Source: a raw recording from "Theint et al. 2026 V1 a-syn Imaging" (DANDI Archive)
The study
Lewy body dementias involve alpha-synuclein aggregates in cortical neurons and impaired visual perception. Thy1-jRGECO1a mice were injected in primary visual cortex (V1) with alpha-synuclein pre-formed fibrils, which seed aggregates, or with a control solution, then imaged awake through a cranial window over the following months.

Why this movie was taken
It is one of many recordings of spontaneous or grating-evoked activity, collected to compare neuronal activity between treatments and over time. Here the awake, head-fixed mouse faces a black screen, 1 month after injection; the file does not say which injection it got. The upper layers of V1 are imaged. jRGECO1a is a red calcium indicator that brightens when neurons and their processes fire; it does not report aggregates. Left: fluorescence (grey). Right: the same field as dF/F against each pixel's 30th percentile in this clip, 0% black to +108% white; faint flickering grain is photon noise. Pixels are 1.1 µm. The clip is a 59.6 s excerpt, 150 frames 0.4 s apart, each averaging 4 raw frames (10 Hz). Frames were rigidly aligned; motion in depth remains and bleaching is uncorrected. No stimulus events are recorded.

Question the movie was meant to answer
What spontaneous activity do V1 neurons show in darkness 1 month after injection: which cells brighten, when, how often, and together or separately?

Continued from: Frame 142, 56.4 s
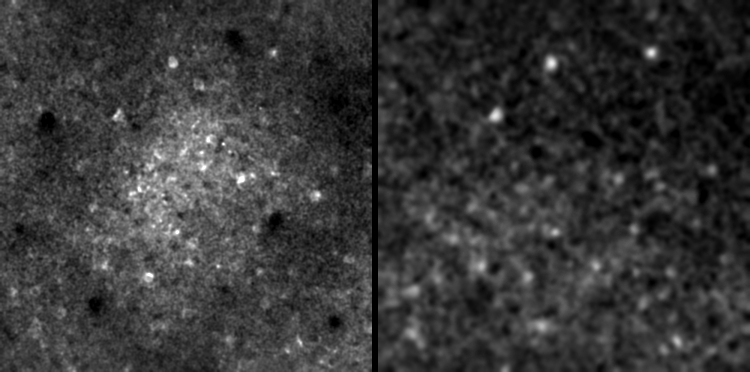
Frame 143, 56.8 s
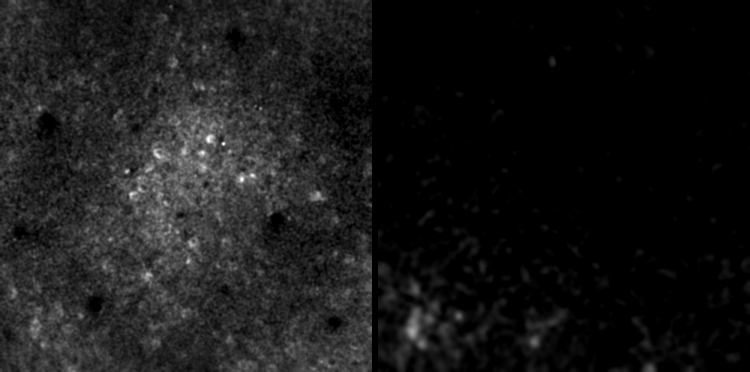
The broad activity collapses within one frame into a field-wide lull. Neuropil falls from about 18% above baseline to 7% below it, and quiet somata darken too because their signal includes the processes around them. Calcium in fine processes can clear this fast with an indicator that halves in under 0.2 s, so shared drive has probably stopped abruptly, as at 28.4 s. The known rings and compact points remain in place. The fine pattern matches the resting one slightly less well than in most frames, so a small movement may contribute.

The three upper-field somata that led at 56.4 s fall to faint residues or baseline, which fits the end of short bursts.

Only the lower-left corner and a few lower-edge patches stay raised, by nearly 10% while the upper field is as far below baseline. The same corner lit up alone at 8.4 and 51.6 s, so it probably holds a local group of neurons and processes that can stay active when the rest of the field quietens, although a tilt of the plane would look similar here.

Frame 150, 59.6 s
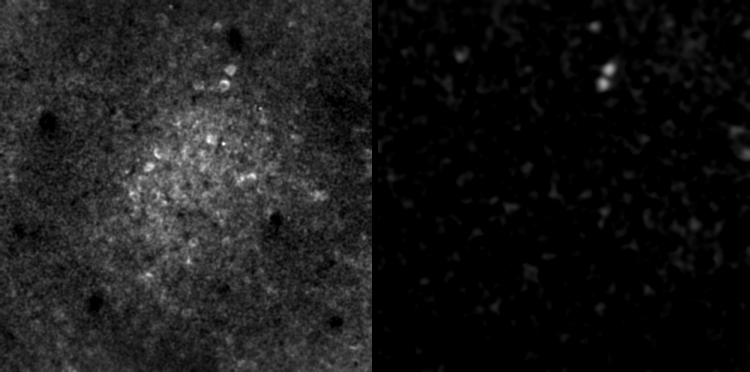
The network returns to sparse firing between further lulls, ending with the two adjacent neurons above the cluster raised together. Somata and neuropil recover by 57.2 s, drop below baseline across the field at 57.6 s, recover, and sink again at 59.2 s to about 10% below baseline, the lowest point of the minute. At 58.4 s the close upper-right neighbour of the brightest resting soma bursts at the top of the scale and is gone by 58.8 s. Two lower-edge somata, raised at 58.4 s and weaker at 58.8 s, also decay as calcium clearance predicts.

The lower soma of the pair leads at 58.8 s without its partner, is near its resting level at 59.2 s with its ring still visible, and returns at 59.6 s with the partner about 15 µm away. Two separate bursts explain this best. The pair also rose together at 54.8 s, but each has fired without the other, the lower one at 47.6 s and the upper one at 18.0 s, so any common input acts only at times.

Over the minute, strong firing stays mostly sparse and changes membership, while neuropil rises and falls together across the field and more cells tend to fire when it is high.

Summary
Pyramidal neurons in the upper layers of V1 fire without visual input, probably driven by recurrent, thalamic and arousal-related signals. Each burst admits calcium, which brightens jRGECO1a until calcium is cleared and the indicator unbinds, with a half-decay of only 110-180 ms in this kind of mouse (PMC6181368). The network starts almost silent at 0.0 s, then alternates between lulls and short spells in which a few scattered somata fire. Membership changes: the brightest resting cluster soma leads at 18.0 s, the soma above the cluster at 22.0 s, a soma below the cluster at 36.4 s, and an adjacent pair above the cluster at 59.6 s. Most transients fade within a second, but the upper-left cluster soma bursts repeatedly from 41.2 to 45.6 s. Around the somata, neuropil swings together across the field, up by 15-20% at 0.8, 27.6, 50.4, 54.8, 55.6 and 56.4 s, and down by 6-10% at 3.2, 18.4, 28.4, 34.0, 37.2, 56.8 and 59.2 s. Each swing lasts a second or so at most. The resting rings and compact points keep their pattern through these swings, so fluctuating shared input explains them better than cortex moving in depth. A small movement or a general change in brightness cannot be excluded, although regional differences argue against the latter as the whole cause.

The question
The movie answers partly. Strong spontaneous firing is sparse and scattered: typically about two somata exceed 60% dF/F in a frame, and at most about fourteen, at 56.4 s. Some cells recur, including the brightest cluster soma (4.8, 18.0, 20.4, 26.0, 35.2 and 53.6 s), the soma above the cluster (10.4, 22.0, 26.0, 31.2 and 45.2 s) and one beside the upper left vessel (8.8, 14.0-15.6, 38.8-39.6 and 48.4-50.4 s). Cells usually keep separate time courses, and after removing local neuropil their signals are almost uncorrelated in pairs. Yet firing is not fully independent: more somata stand out when neuropil is high (about seven) than when it is below baseline (about two). So neurons fire mostly separately, on top of a weakly shared rise and fall, and no burst includes all cells. Event rates remain uncertain because 0.4 s frames cannot count spikes. No running or pupil signal is available to identify the shared drive; in one study most V1 excitatory neurons did not respond to locomotion in darkness (PMC5030095). Without the injection identity, nothing here can be attributed to alpha-synuclein.

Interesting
First, the upper-left cluster soma bursts for about 4 s from 41.2 s, with dips at 42.0 and 43.6 s. It may have unusually persistent drive or high excitability; the dips and fast indicator make slow calcium clearance unlikely. I am confident the signal is real but unsure of the cause. Faster imaging with targeted electrical recording would resolve the spike trains.

Second, two somata about 15 µm apart above the cluster rise together at 54.8 and 59.6 s, yet the lower one fires alone at 47.6 and 58.8 s and the upper one is raised without its partner at 18.0 s. They may share input only sometimes, or coincide by chance. Confidence is low. Longer volumetric imaging, with correlations tested against shuffled times and distance-matched pairs, would help.

Third, neuropil across about 400 µm rises and falls almost as one while individual somata do not. Coherent neuropil with weakly correlated cells is known in V1 (PMC5519560), so this may report shared synaptic input. Confidence is moderate for a shared signal and low for its source. Recording running, pupil size and field potential, with an inert structural label in a second channel, would separate input from movement.

